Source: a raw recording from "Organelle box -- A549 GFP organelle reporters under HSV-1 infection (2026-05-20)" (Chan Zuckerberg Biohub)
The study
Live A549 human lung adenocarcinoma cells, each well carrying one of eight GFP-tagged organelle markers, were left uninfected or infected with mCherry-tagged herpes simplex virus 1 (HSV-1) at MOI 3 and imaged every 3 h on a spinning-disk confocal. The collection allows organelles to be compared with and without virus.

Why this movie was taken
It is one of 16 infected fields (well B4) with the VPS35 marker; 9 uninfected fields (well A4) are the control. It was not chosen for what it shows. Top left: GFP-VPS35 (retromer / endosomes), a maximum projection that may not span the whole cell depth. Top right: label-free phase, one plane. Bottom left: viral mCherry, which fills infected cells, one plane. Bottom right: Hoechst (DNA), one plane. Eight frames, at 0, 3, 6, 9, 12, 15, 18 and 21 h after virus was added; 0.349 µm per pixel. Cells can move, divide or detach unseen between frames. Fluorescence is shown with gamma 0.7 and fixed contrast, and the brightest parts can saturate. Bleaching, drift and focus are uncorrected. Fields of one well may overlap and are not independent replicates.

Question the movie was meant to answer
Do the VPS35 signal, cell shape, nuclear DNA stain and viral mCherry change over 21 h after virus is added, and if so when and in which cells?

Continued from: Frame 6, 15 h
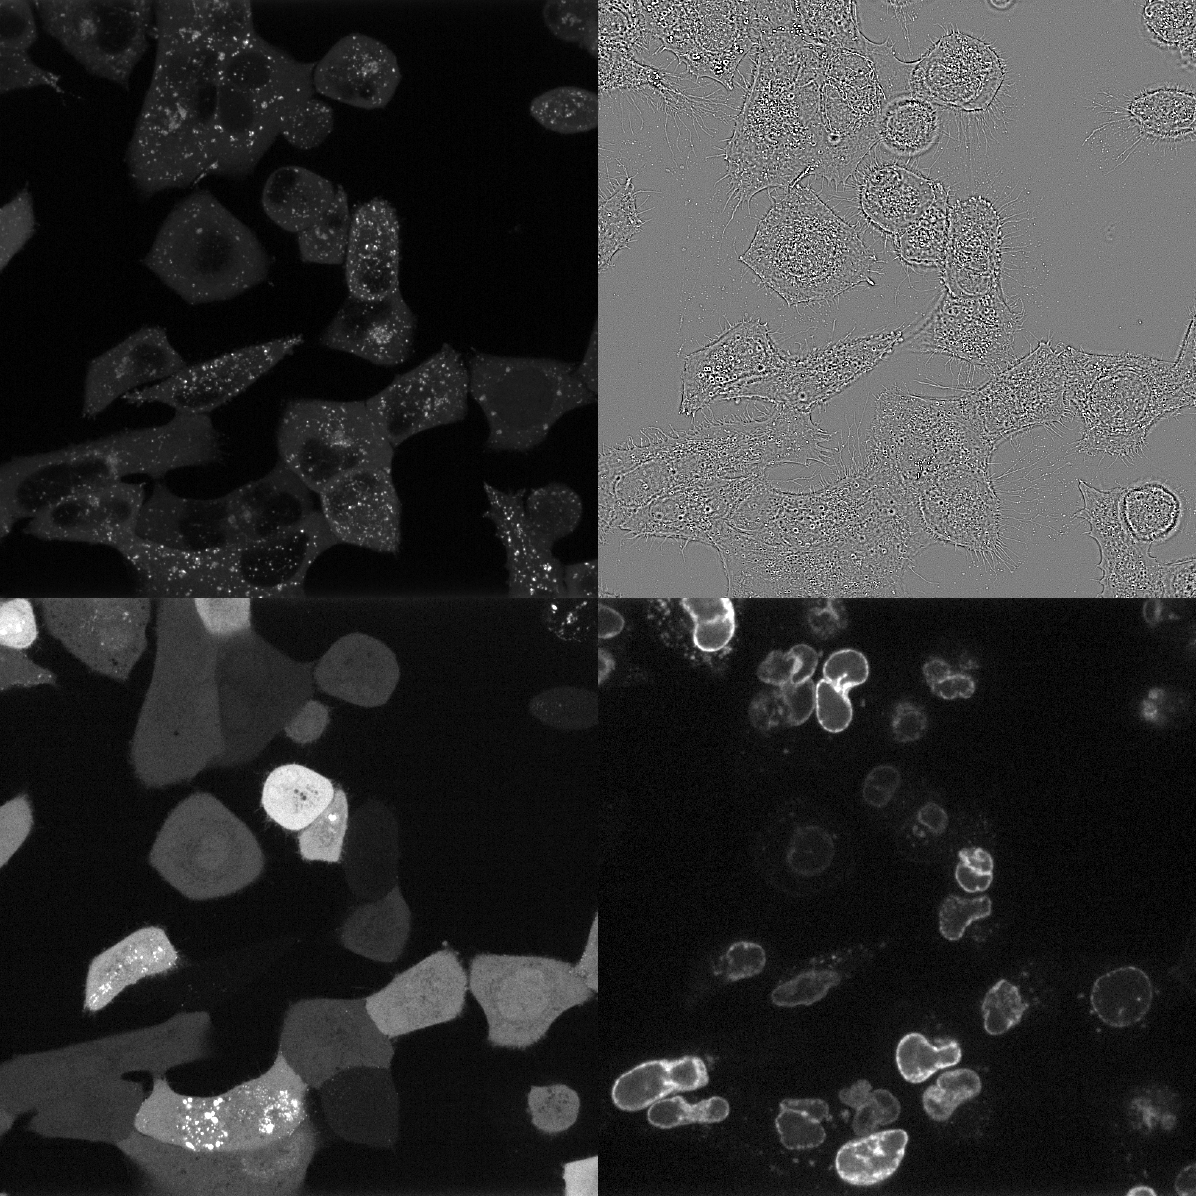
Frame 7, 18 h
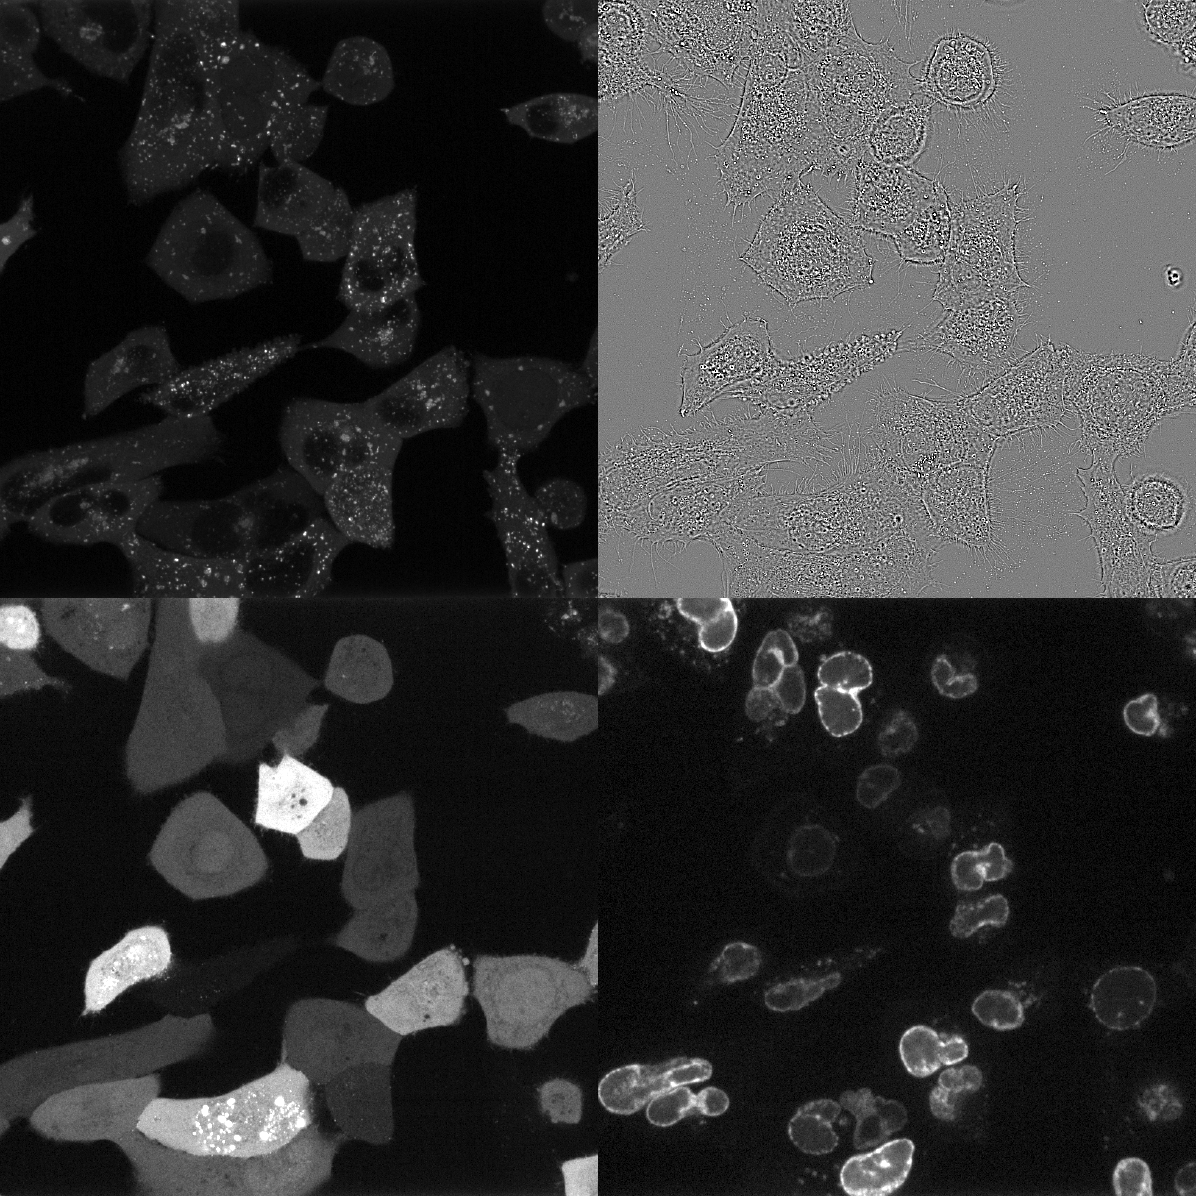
Late-starting cells are still climbing into infection, while some of the earliest ones have reached a plateau. The upper column cell has risen from very faint to moderate mCherry and re-spread, and the upper-right cell has brightened about threefold, its small mCherry specks are plainer and its nucleus is sharply rim-stained. The left neighbour of the bottom foci-bearing cell has also risen sharply. By contrast, the right-margin cell has not changed since 12 h and the central cell rises only slightly; both stay attached, so viral protein output there may be balanced by turnover or limited by host decline. A plateau does not simply follow an early start, because the brightest upper-centre cell, also positive by 6 h, is still rising.

That cell has flattened from round to angular, so even strong expression with rounding is not terminal. Round spaces excluding mCherry have enlarged inside it, probably vacuoles. The bottom cell's nuclear mCherry foci look coarser, perhaps through merging or continued accumulation.

VPS35 now forms a clump beside the nucleus in more cells, including the upper-right cell and the strongly positive neighbour of the right-margin cell. Scattered puncta remain in the column and near-negative spindle cells but are sparse in the central and right-margin cells. Retromer endosomes thus appear to be both thinning out and gathering centrally, to different degrees in different cells.

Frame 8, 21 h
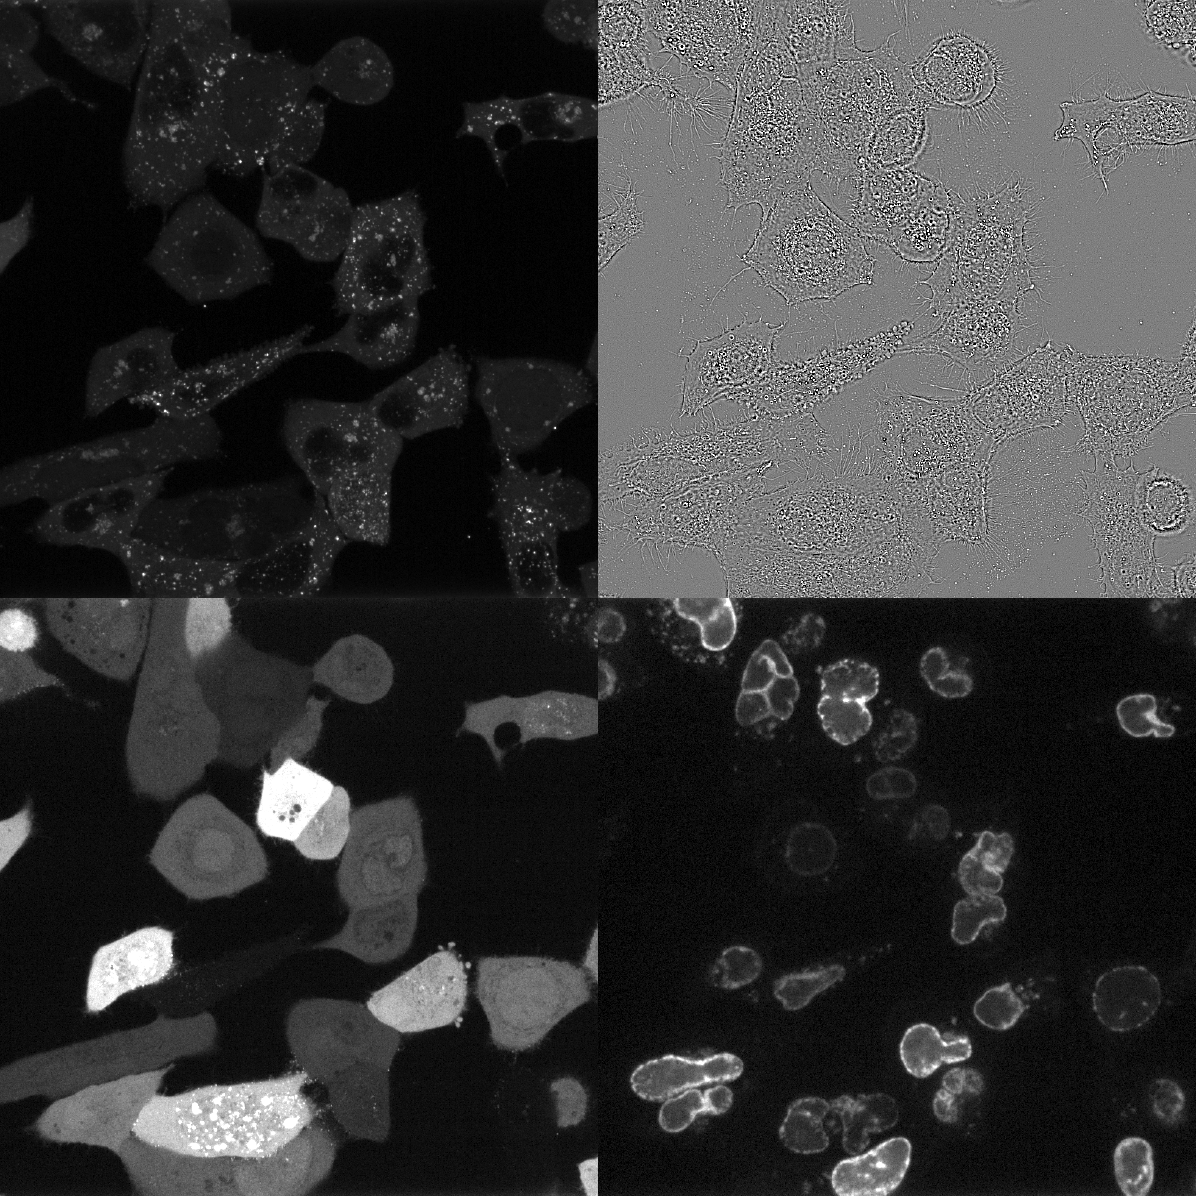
Infection is still advancing inside cells that mostly remain attached, with no wave of lysis by 21 h. In the upper column cell, mCherry is now clearly visible in the lobed nucleus, where Hoechst stains mainly the rims. Viral protein may be accumulating in replication compartments there, although a shift in the imaged plane could also reveal the nucleus. The brightest upper-centre cell has more round mCherry-free spaces, extending its probable vacuolation, and the bottom cell's foci are larger and rounder.

The upper-right cell has gone from compact to elongated, with new protrusions around a round gap, so its cytoskeleton can still drive spreading after chromatin has marginated. The strongly positive cell beside the right-margin cell has more mCherry-filled blebs along its edge, perhaps from cortical stress.

That blebbing cell has fewer VPS35 puncta than at 18 h, but with its juxtanuclear clump they hold about the same share of its signal; the central and right-margin cells have few. A cell below the right-margin cell that still lacks diffuse mCherry keeps many bright puncta. Across this and two other infected fields, fine VPS35 puncta are about 30% sparser per cell area than at 0 h, whereas three uninfected fields show no such fall. The loss therefore goes with infection, though the cytosolic signal has dropped too, so retromer has not simply moved from endosomes into the cytosol.

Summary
Retromer, reported by GFP-VPS35, cycles between the cytosol and endosomes, where it helps recycle cargo. HSV-1 meanwhile expresses its genes in the nucleus, replicates its DNA there and displaces host chromatin. At 0 h the cells were spread, with VPS35 puncta, textured nuclei and no viral mCherry. They then retracted, mostly before detectable expression: covered area fell from about 76% to 57% by 6 h and 45% by 15 h, though some cells later re-spread. One cell was barely mCherry-positive at 3 h, a minority by 6 h and nearly all by 15 h, so expression was strongly staggered. From 9 h, Hoechst increasingly outlined nuclear rims around cleared interiors, probably filled by replication compartments; by 21 h most nuclei showed this, some late starters while mCherry was still faint. Some early expressors levelled off and were overtaken, while the brightest kept rising. VPS35 puncta thinned out in some early expressors, and from 12 h VPS35 gathered into a clump beside the nucleus in a growing number of cells. Most cells stayed attached at 21 h, with no lytic wave.

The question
Yes for viral mCherry, nuclear DNA and cell shape; more cautiously for VPS35. Expression starts between 3 and 15 h depending on the cell, and chromatin margination is evident from 9 h and widespread at 12–21 h; uninfected nuclei stay textured. Contraction starts by 3 h and includes mCherry-negative cells, yet it goes with the infected well: two other infected fields shrink as well (65% to 40% and 52% to 23% covered), while three uninfected fields spread to 85–96%. Fine VPS35 puncta become about 30% sparser per cell area by 21 h in three infected fields and not in three uninfected ones. The fall is uneven: the central and right-margin cells lose most puncta by 9–12 h, while others keep many at 21 h. Cytosolic VPS35 signal falls too, so release into the cytosol is not shown; bleaching, cell thickness and having one well per condition limit the reading.

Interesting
1. Bright mCherry foci fill the two nuclei of the bottom cell from 12 h (about 95% of their area is nuclear at 12–18 h); the lower-left cell has foci over the nucleus and in the cytoplasm by 15 h. They could be replication or capsid-assembly sites, or aggregates: some fluorescent tags on the capsid protein VP26 make it aggregate in the nucleus (PMC3432071), and the tagged protein here is not stated. The location is clear, the identity unknown. Test by staining for ICP8 and capsid, with correlative electron microscopy.

2. VPS35 collects into a hazy juxtanuclear clump in many infected cells from 12 h, unlike the separate puncta of uninfected cells. In infected fibroblasts, early endosomes gather around juxtanuclear Golgi and viral glycoprotein membranes (PMC7948757), so this may be an assembly region. I am fairly confident of the clump, unsure of its nature. Test with TGN46, EEA1 and glycoprotein staining, and by asking whether depleting VPS35 changes the clump.

3. The right-margin cell expresses first but plateaus from 12 h and is overtaken, while its Hoechst ring widens from about 15 to 22 µm across between 9 and 21 h. Nuclear volume is known to grow with the replication compartment (PMC5473834), but flattening as the cell spreads could add to the width in one plane. Test with z-stacks, ICP8 labelling and single-cell measurements of protein synthesis.

